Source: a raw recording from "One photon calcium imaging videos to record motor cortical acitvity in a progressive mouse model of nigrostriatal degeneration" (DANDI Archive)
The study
The authors image primary motor cortex (M1) repeatedly, at several ages, in freely moving MitoPark mice, which gradually lose nigrostriatal dopamine neurons, and in controls, during a reach-to-grasp task. They ask how motor cortical activity and skilled movement relate to declining striatal dopamine.

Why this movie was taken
It is one of many recordings, not chosen for its content. It shows control mouse ncb1847 at the 14-week age point; the listed cells are layer 5 intratelencephalic (IT) neurons. AAV-delivered CaMKII-GCaMP6f (excitatory neurons) brightens as calcium rises. M1 is viewed from the side through a prism GRIN lens with a head-mounted one-photon microscope at 20 Hz. Left: fluorescence at fixed contrast, with out-of-focus glow; any blood vessels look dark. Right: same field, local dF/F minus its 25 px blur, zeroed at each pixel's 25th percentile, -0.2% (black) to +3.0% (white); field-wide changes are removed, and vessel edges can show with motion or width changes. Seven raw frames are averaged per frame (about 0.35 s), blurring fast events. The clip covers 0 to 59.45 s, excerpted from a longer session (raw frames 10505-11701 of 24656). No motion or bleaching correction; reach times and scale not given; orientation may be rotated or mirrored.

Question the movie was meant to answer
Which places in the M1 field change in calcium signal during a reach-to-grasp session in a control mouse, when, and are the changes local or shared?

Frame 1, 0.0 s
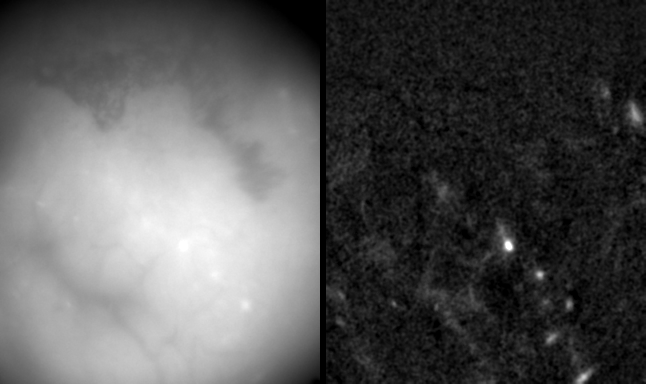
Layer 5 IT neurons of the forelimb motor cortex are excitatory pyramidal cells that link M1 with other cortical areas and with the striatum on both sides. When such a cell spikes, voltage-gated channels admit calcium, GCaMP6f binds it and brightens, and the signal decays over a few hundred milliseconds as pumps and buffers clear the ion, so sustained brightness usually means repeated firing. In this control mouse the nigrostriatal dopamine input should be intact, giving a reference for how these ensembles behave while the animal reaches for food.

At the start, activity is sparse. One compact, probably somatic source near the centre is far above its own quiet level, with a fainter streak running from it that may be its apical dendrite or out-of-focus tissue. A handful of weaker sources, scattered along a diagonal from this cell toward the edge of the field, and another pair on the far side, are also raised, while most of the tissue is near baseline. The raw view shows strong diffuse glow from labelled neuropil and deeper cells, crossed by dark, branching vessels that absorb light. Several of the active cells are also bright there, which could reflect high expression as well as calcium. Whether any of this accompanies a reach is unknown.

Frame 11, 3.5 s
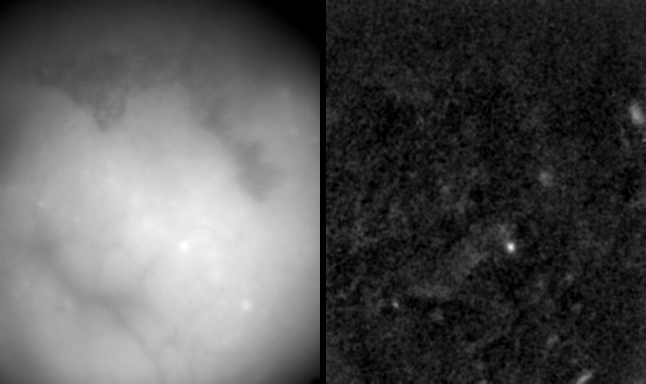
Activity passes between small groups of neurons rather than rising across the field. Within the first second a compact source and a broader, hazier patch, both on the far side of the central cell from the initially active row, brighten together. They peak near 1.0 s and are mostly gone by 2.8 s. Shared input could explain their overlap, and the patch is probably an out-of-focus cell or neuropil. The fade takes over a second, suggesting that spiking tapered off rather than stopped at once.

In the row, the nearest source dims, and an elongated one brightens almost beside it around 1.7 s, perhaps a neighbouring cell. By 3.5 s most of the row is faint, while a weak new source appears on the opposite flank.

The central cell dims but stays raised, consistent with repeated firing. The haze beside it fades more than the cell does, weakening the apical dendrite reading. Faint bands near vessels may reflect slight tissue movement.

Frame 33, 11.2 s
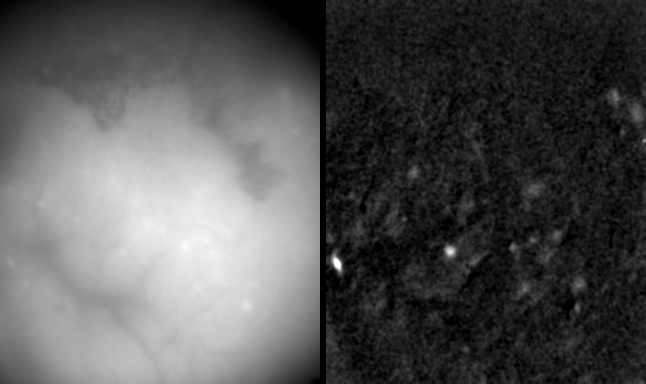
The active set of neurons turns over almost completely, with cells firing in separate bouts that sometimes start together. The central cell dims from 4.9 s over several seconds, as expected if its firing slows. A close neighbour rises by 5.9 s, peaks near 6.3 s and falls by 7.7 s. It then jumps to a stronger peak at 8.4 to 8.8 s before fading, so it probably fired two bouts. A hazier source nearby, probably a deeper cell, is strongest around 7.3 to 8.7 s.

Two more cells then take over. One at the field's edge goes from undetectable at 7.3 s to strongly raised by 8.4 s, becomes visible in raw fluorescence, and peaks near 9.5 s, suggesting a burst. Another, between it and the centre, stays weakly raised from 6.6 to 9.4 s, then jumps within about 0.7 s to a peak near 10.5 s and is falling by 11.2 s. That looks like a sudden burst rather than slowly accumulating spikes.

The neighbour's second bout, a third cell just beyond it and the edge cell all step up between 7.7 and 8.1 s, so a brief shared drive is possible there. The other onsets are staggered.

At 4.9 s a thin streak briefly lines up with the central cell. It could be a dendrite or a separate cell's process. Curved, dark-edged bands beside vessels probably reflect movement or vessel width.

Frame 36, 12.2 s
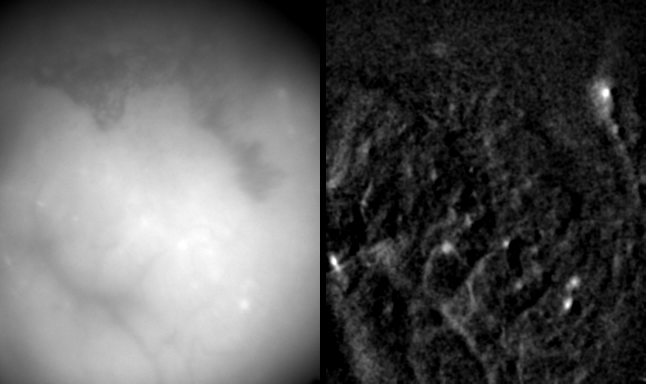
Individual neurons carry on their own bouts until 11.9 s, when the brain shifts under the lens and the whole field brightens with it. Over those 0.7 s the edge cell dims slightly, as does the cell between it and the centre, so calcium is already clearing in both. On the opposite flank one cell strengthens and a source near the far edge is weakly raised, both before the jump, so these are more likely calcium.

By 12.2 s bright cells across the raw view have all moved the same way by a small amount, and paired bright and dark edges outline vessels and cells throughout the map. Vessel dilation would be slower and would not carry the cells along, so the tissue probably moved as the animal did, perhaps with a head or forelimb movement. The new curved lines are therefore not dendrites lighting up. The far-edge source's sudden brightness is mostly displacement added to a weak earlier signal.

In the same step raw fluorescence rises by about 2% everywhere, which the local map removes. Sliding the tissue by this little would not brighten the whole field, so a shared signal accompanies the movement. It could be neuropil calcium across the labelled tissue, but blood volume, focus or light delivery are not excluded.

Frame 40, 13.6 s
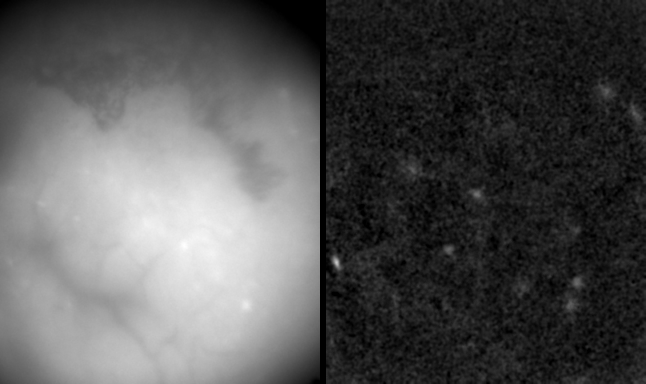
The brain settles back into place while a field-wide brightening dies away, leaving a few neurons raised on their own schedules. The tissue held its displaced position for about a second, then returned between 13.3 and 13.6 s as nearly all the paired edges vanished together. Calcium clearance could not erase so many structures at once, so this confirms movement, perhaps a posture held and released. The shared rise in raw fluorescence peaks at nearly 3% at 12.6 s and has halved by 13.3 s, while the tissue is still displaced. It is therefore not simply displacement; fading neuropil calcium would fit, though blood volume could too.

The far-edge source collapses with the return, so much of its earlier brightness came from displacement, though a weak remainder suggests real calcium. The opposite edge cell stays raised but keeps dimming, and the cell between it and the centre is weaker.

Two changes fit genuine local transients because they occurred while the tissue was held steady. One cell on the opposite flank peaked near 12.6 s and faded. Another, nearer the centre, appeared at 13.3 s and persists after the return. Their different timing argues against both simply following the movement.

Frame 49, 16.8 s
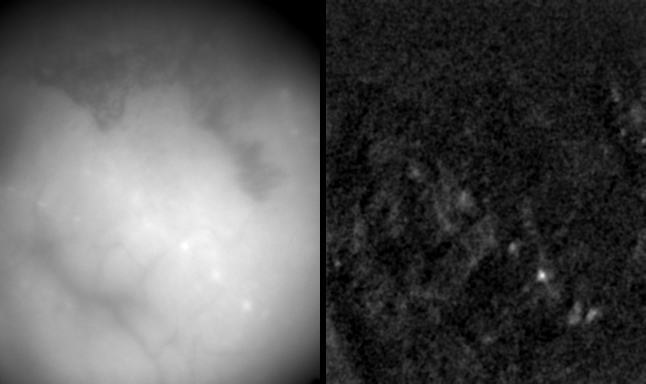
The active ensemble turns over again, and a second tissue shift interrupts it. The edge cell's calcium keeps draining, weak by 14.7 s and near baseline by 16.8 s. A decline spread over several seconds is much slower than GCaMP6f clearance after one burst, so its spiking probably tapered off. While the tissue is steady, a source close to the central cell brightens weakly at 14.0 to 14.4 s. The flank cell that peaked near 12.6 s flashes again at about 14.4 s and is nearly gone by 15.4 s, so it probably fired two brief bouts less than 2 s apart.

Vessel outlines reappear at 15.4 to 15.7 s and mostly vanish by 16.1 s, so the brain probably moved again, for less time than before and with a weaker brightening of the whole raw field. One neuron becomes apparent near the end of this shift, but keeps brightening after the tissue settles and by 16.8 s stands out in raw fluorescence, so calcium probably drives its rise. A movement-related response is possible but unproven.

The faint streak meeting this cell could be a dendrite. Broad patches and a split-looking pair nearby may reflect renewed slight displacement or deeper neuropil.

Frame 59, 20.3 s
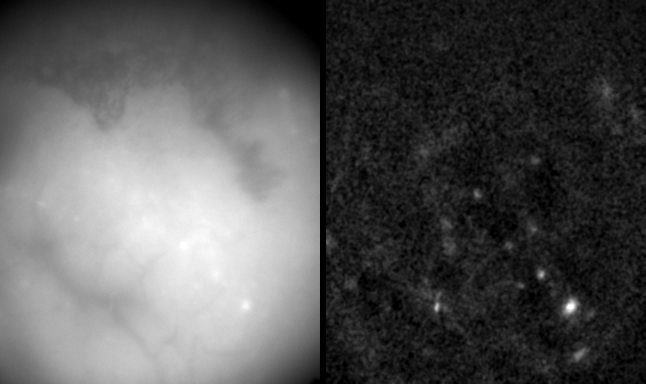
Neurons in this patch of M1 fire in separate, repeated episodes, and close neighbours do not stay in step. The cell that was strongest at 16.8 s dims until it is barely detectable at 18.5 s, then brightens again at 19.2 to 19.6 s and fades. Calcium had nearly cleared between the peaks, so this probably marks a second bout of spiking.

Near the edge, the pair I suggested might be split by displacement now looks like two sources: the outer dominates at 17.5 to 17.8 s, while the inner takes over from 19.2 s and is strongest at 20.3 s, also brightening in raw fluorescence. Above the centre, one source peaks around 17.5 s and its neighbour around 18.5 s, then decays over nearly 2 s. Such alternation argues against simple common drive, though local inhibition, different inputs or chance could produce it.

A thin streak beside a dark vessel brightens from baseline at 17.5 s to a peak at 18.2 s and persists. The tissue barely moves over those frames, so a changing vessel edge is unlikely and calcium in a neuronal process, perhaps a dendrite, is the better reading.

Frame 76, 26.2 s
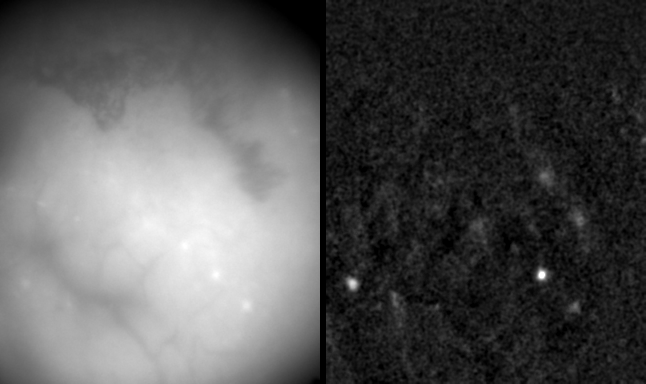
The active set of neurons empties and refills, with one cell's activity ending slowly while others start on their own schedules. The inner edge cell, strongest at 20.3 s, dims over about 6 s. A separate source still nearer the edge rises to a peak near 21.3 s and fades over about 3 s. Both declines are much slower than GCaMP6f clearance after a single burst, so firing probably tapered off. Meanwhile a compact cell flashes at 21.3 s and is weak by 22.4 s, as a hazier neighbour rises, suggesting brief, staggered bouts.

Raw fluorescence across the whole field stays about 2% raised from 20.6 to 22.4 s, with the tissue almost still, and falls back by 23.4 s as the local sources thin out. This shared rise does not depend on displacement. It may be neuropil calcium accompanying the local firing, though blood volume or light delivery could also contribute.

By 24.1 s few sources remain. A cell that had faded from its moderate level at 20.3 s is then the brightest at 25.2 s, also in raw fluorescence, and probably resumed firing. Faint curved lines at 25.2 s suggest slight tissue movement, but they fade by 26.2 s while this cell stays bright, favouring calcium. A cell at the opposite edge, faintly raised at 24.1 s, becomes strong at 26.2 s. The soft new patches may be deeper cells or neuropil.

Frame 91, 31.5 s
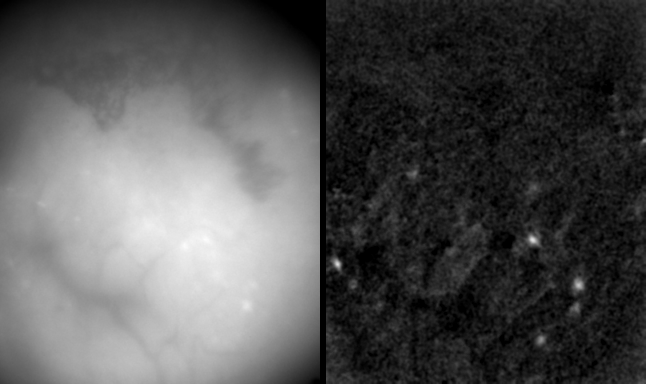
Firing passes through another series of neurons, with old episodes ending as new ones begin. The cell at the opposite edge peaks near 27.0 s and fades over the next few seconds, while the cell that led at 25.2 s dims to near baseline by about 28.7 s. A source above the centre is bright at 27.3 s and nearly gone by 28.7 s. A more central one appears by 27.6 s, before that source has faded, peaks near 28.3 s and is weak by 30.8 s. These staggered, mostly local bouts again look unlike one shared drive.

Vessel outlines sharpen at 29.7 s, so the tissue probably shifted, then largely fade. An edge source faint at 28.7 s is stronger during the shift and remains at 31.5 s, favouring calcium. On the other flank one cell rises abruptly by 30.1 s, is the strongest source at 30.4 s and is already fading by 31.5 s, a brief burst, while a second rises by 29.7 s and stays bright. A third follows at 31.5 s, becoming visible in raw fluorescence too. A link with movement is possible but unproven. The broad patch bordered by vessels is probably residual displacement, focus or blood-volume change, though neuropil calcium could contribute.

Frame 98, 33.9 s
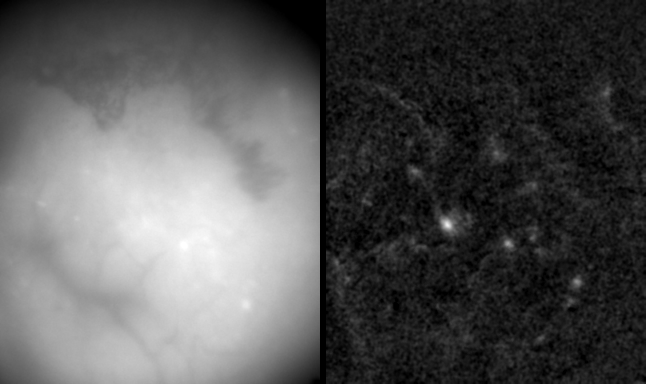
Firing passes to a new group of neurons, some overlapping, as the tissue settles. The strongest cell at 31.5 s stays bright through 32.2 s, when a close neighbour also rises, then both fade. The cell at the opposite edge dims too. Near the centre, a weak glow at 32.2 s becomes a compact source by 32.9 s and climbs to 33.9 s, as expected if spikes keep adding calcium faster than the cell clears it. Its surrounding haze may be scattered light, neuropil or a deeper cell.

A thin streak runs from this cell toward another source between 32.9 and 33.6 s. It could be a dendrite, but that source was already raised at 31.5 s and dims while the near-central one grows, so they are probably separate cells. Several hazier sources brighten around 32.9 to 33.2 s, so some shared input is possible, yet the central cell that led at 0 s brightens only by 33.9 s, after a long quiet period. A slight shift in that frame may add to its rise.

The broad vessel-bordered patch is gone by 32.9 s, probably because tissue position or focus recovered; faint outlines at 33.9 s suggest another slight shift.

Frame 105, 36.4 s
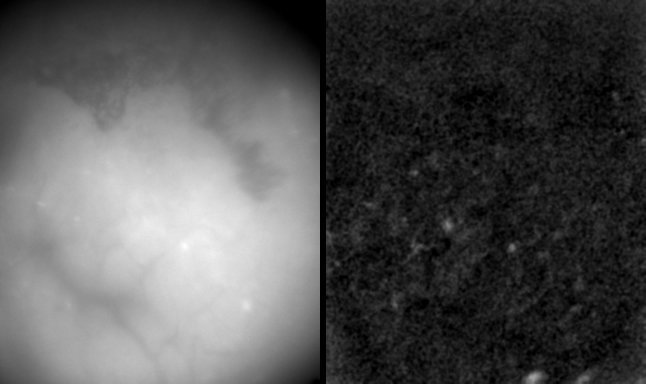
The neurons grow quieter across most of the field, while a new pair becomes active at its edge. The cell that grew near the centre dims before the tissue shift and is weaker by 36.0 s, consistent with reduced firing, although its sharpest drop coincides with the tissue's return and may be partly displacement. A close neighbour appears at 34.6 s, holds to 35.3 s and is lost by 36.0 to 36.4 s, suggesting a brief bout. The original central cell stays raised to 35.3 s, then fades too. Raw fluorescence across the field also drops by about 2% between 35.3 and 36.4 s, so the quieting is partly shared.

The brain shifts from about 35.0 to 35.7 s, outlining vessels and brightening a far-edge patch, all of which disappear by 36.0 s. Calcium did not spread along those outlines. The new edge pair is visible by 35.7 s but strengthens after the shift, favouring calcium in cells partly outside the field or focus. Slight residual displacement could contribute. Another small source near a vessel also outlasts the shift, then fades. A shared movement-related input is possible but unproven.

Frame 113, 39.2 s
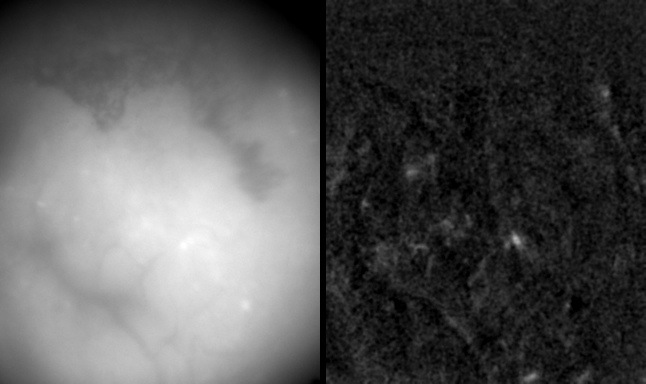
Firing stays sparse for most of this interval, with brief bouts in a few cells while the edge pair remains active. The pair is raised until 38.8 s, and its stronger member brightens again near 38.1 s, so repeated spiking probably maintains its calcium. A source near the centre fades from 36.7 to 38.1 s, and a close neighbour flashes at 37.8 s and is almost gone in the next frame, as expected for a short burst. On the upper flank, a hazy source is raised from 37.4 to 38.1 s, then a more compact one beside it takes over by 38.8 s, probably a separate cell.

At 39.2 s vessel outlines reappear, so the tissue probably shifts again. A source beside the faint central cell brightens in the same step and appears in raw fluorescence as a second spot, which displacement alone explains poorly; a neighbour's calcium rise is likely. The edge pair's simultaneous dimming is harder to interpret. A thin, hooked streak barely changes throughout, so a dendrite and a vessel edge both remain possible.

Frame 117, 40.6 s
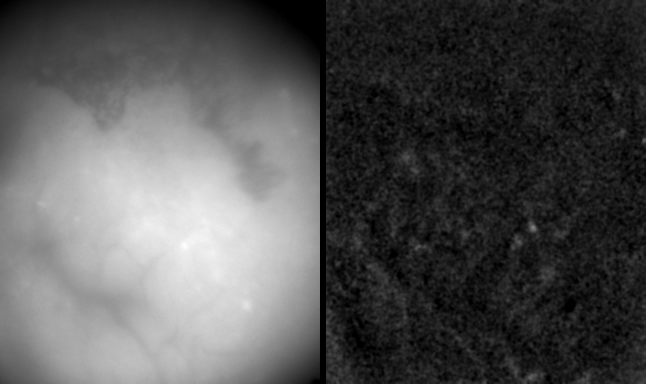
Firing passes between close neighbours near the centre while the rest of the field quiets. The cell beside the central one stays bright at 39.5 s after most vessel outlines have gone, so its rise was probably calcium rather than displacement. It dims by 39.9 s, as expected once firing slows. By 40.2 s a compact source slightly farther out has brightened while a weak glow remains near the first, so this looks like a second cell starting rather than one cell moving. Both are still raised at 40.6 s, though weakly.

The edge pair lingers and then fades, and the hazy source on the upper flank declines unevenly, so the pair's longer episode is probably ending. The hooked streak briefly shows an oblique limb at 39.9 to 40.2 s, then weakens. That change modestly favours calcium in a neuronal process, but faint outlines at 40.2 and 40.6 s suggest slight tissue movement, which could also produce it.

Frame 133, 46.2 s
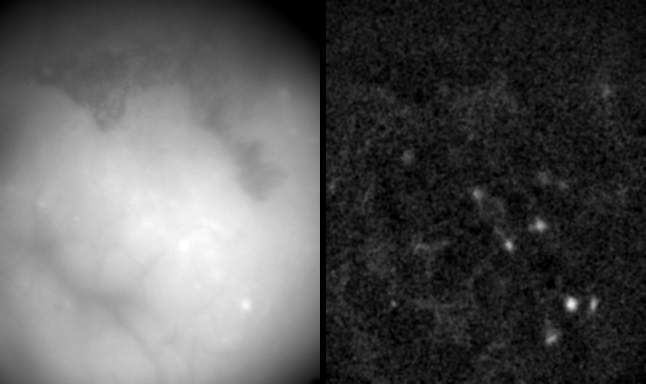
Firing recovers from the lull, passing through a staggered set of neurons and ending with several active together. A cell beyond the central pair is strongest at 41.3 s and weaker by 42.3 s, when closely spaced neighbours have joined it and two sources above the centre have brightened. Most of these weaken by 43.4 s, as expected after brief bouts.

The most striking change is in one cell farther out. It lies below its own quiet level at 40.6 s, is visible by 43.4 s, and is the strongest source from 44.4 s onward, also brightening in raw fluorescence, so it probably went from near silence to sustained spiking. Two nearby sources join it by 46.2 s. The central cell resumes too, rising from 44.4 to 45.1 s as its neighbour dims; by 46.2 s a source slightly offset from that neighbour, probably another cell, is bright.

An elongated source near a large vessel rises from 41.6 s, peaks at 43.0 s and fades over about 3 s. The tissue is nearly steady, so this favours calcium, in a cell and its process or in adjoining cells. From 45.1 to 46.2 s raw fluorescence across the whole field also rises by nearly 2% with the tissue almost still, so shared input may contribute to the late clustering, although local onsets still differ.

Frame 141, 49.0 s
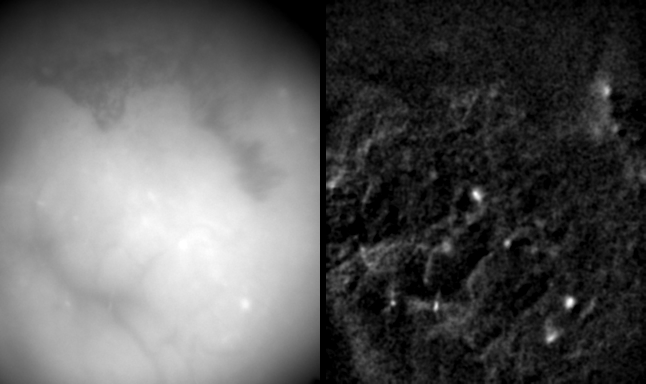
Firing shifts within the active group while the tissue moves on and off. The outer cell that led at 46.2 s dims only modestly, consistent with continued spiking. One neighbour keeps climbing to a peak near 47.6 to 47.9 s, whereas the other fades. A cell nearer the centre drops sharply between 46.5 and 47.2 s as the uppermost cell of the central row climbs to a first peak near 47.9 s, so the late cluster was not one shared burst. The uppermost cell dips by 48.6 s and is rising again by 49.0 s, suggesting a second bout.

At 46.5 s, with the tissue steady, a faint line links the outer group to the central cell. It could be a dendrite, though it is gone by 47.2 s.

Vessel outlines appear at 47.6 s, mostly clear at 47.9 s, then return strongly by 49.0 s, probably from repeated brain movement. Raw fluorescence over the whole field rises and falls with these shifts by 1 to 2%, so a shared signal accompanies them. The far-edge source comes and goes with them, favouring displacement. A short, bright streak near a vessel and a hazier source above it are strong at 47.9 s, which favours calcium, probably in a process and a cell. The beaded line along another vessel remains ambiguous.

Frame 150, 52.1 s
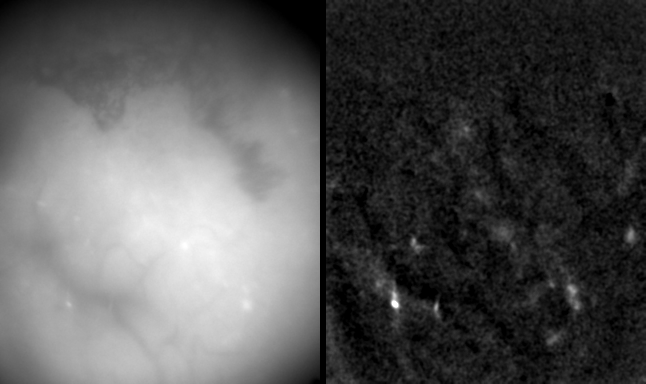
Firing hands over from one neuron to others while the brain stays displaced and the whole field brightens. The uppermost cell of the central row reaches its strongest calcium near 49.4 s, then dims steadily to a weak spot by 51.8 s, with the tissue still shifted, so its firing probably tapered off. Meanwhile a cell beside a large vessel, weak at 49.0 s, brightens by 49.7 s and keeps climbing. It is the strongest source once the brain returns and stands out in raw fluorescence, favouring sustained spiking. This is the place where the elongated source flared at 43.0 s, so the same cell has probably begun a second, longer bout. The nearby short streak also survives the return, though dimmer, supporting real calcium there.

Raw fluorescence across the field climbs to about 4% near 51.1 s and drops to baseline by 52.1 s. The local map hides this. The small displacement cannot by itself produce it, so shared neuropil calcium is possible, with focus, blood volume or light delivery as alternatives.

Between 51.8 and 52.1 s the vessel outlines and the far-edge source vanish together, confirming that displacement produced them. Two sources that emerged during the shift, one between the vessels and one at the opposite edge, persist, so calcium is likely. The outer group's leader drops in the same step, so its decline is ambiguous, and a close neighbour seen beside it by 51.1 s remains, probably a second cell.

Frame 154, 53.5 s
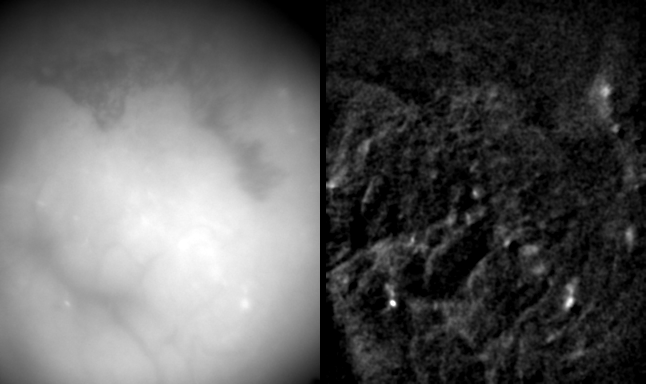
Firing stays sparse and local for about a second, then the whole field brightens and another tissue shift begins. The cell beside the large vessel remains the strongest source although its raw brightening declines by roughly a quarter by 53.2 s, as if its spiking slowed without stopping. The nearby short streak fades steadily until barely visible at 53.2 s. With the tissue nearly steady, that decay looks like calcium clearing from a process or small cell. The hazy source high in the field also weakens by 53.2 s, just as a compact cell above the centre becomes clear. This cell persists at 53.5 s, so it probably began a new bout before the shift.

Raw fluorescence across the field is already up by almost 2% at 53.2 s, before the tissue has moved, and by over 3% at 53.5 s. A shared signal therefore starts ahead of the displacement here, as movement-related neuropil calcium could, though the cause is not shown.

Within the last step, vessel outlines sweep across the map and the far-edge patch returns, as in earlier displacements. The central cell's raw spot seems to dissolve, but only because its surroundings brighten to the display ceiling. Hazy patches between the centre and the outer group, faint at 53.2 s, strengthen then; neuropil calcium and displacement may both contribute. The elongation of the outer group is similarly uncertain.

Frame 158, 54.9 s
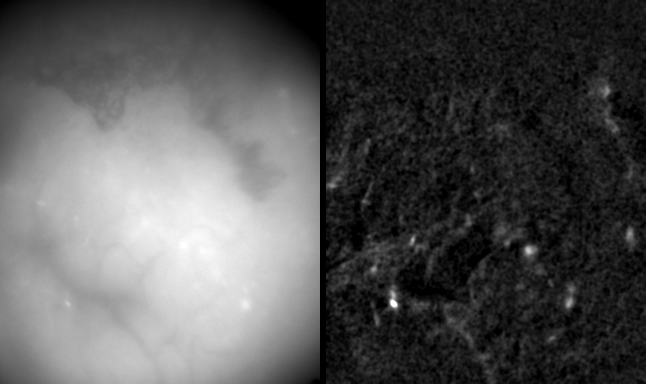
One neuron starts a new bout while the tissue is displaced, as another's bout ends. Of the two hazy patches between the centre and the outer group, one sharpens into a compact source by 54.2 s, brightens in raw fluorescence, and remains strong after the tissue settles. Calcium therefore probably drove this rise, while its companion fades. The cell above the centre weakens within about 0.7 s, while the shift still holds, as expected after a brief burst. The cell beside the large vessel stays brightest and recovers what it lost before the shift, consistent with renewed spiking rather than calcium left over from one burst.

Most vessel outlines fade between 54.6 and 54.9 s, and the field-wide brightening subsides with them, from about 3% to little over 1%. The far-edge patch dims in the same step but does not vanish, so return may be incomplete. The outer group dims then too, making its decline ambiguous. A small source and a short streak near the vessel-side cell, faint at 54.6 s, are clearer afterwards; calcium or residual displacement could explain them.

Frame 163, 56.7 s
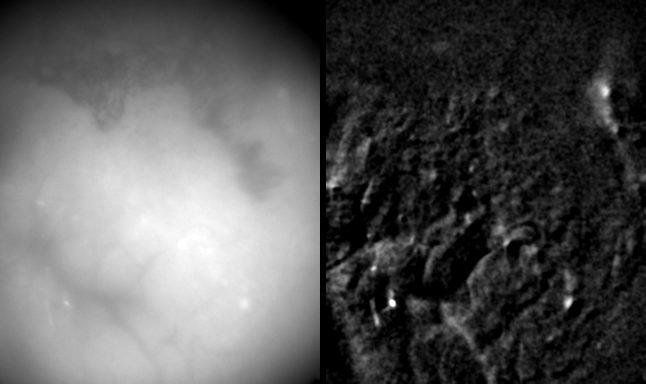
One neuron's bout ends and a fine process becomes active during a short lull, before the brain shifts again. The cell between the centre and the outer group dims steadily from 54.9 to 56.0 s while most vessel outlines are fading, as expected when spiking slows and calcium is cleared. The outer group and the cell at the opposite edge weaken over the same period. The cell beside the large vessel remains the strongest source and reaches its own highest level near 55.6 s, consistent with continued firing.

The short streak beside that cell lengthens and brightens by 55.6 to 56.0 s, when the tissue is steadiest. This favours calcium over the residual displacement I left open, though its parent cell is unknown.

At 56.3 s outlines and the far-edge patch return abruptly and strengthen by 56.7 s, and raw fluorescence across the field climbs again by well over 1%. The movement and a shared signal therefore recur together, as at the earlier shifts, although which leads cannot be told from this step. The outer group's renewed compact spot appears in this same step, so renewed firing there is unproven.

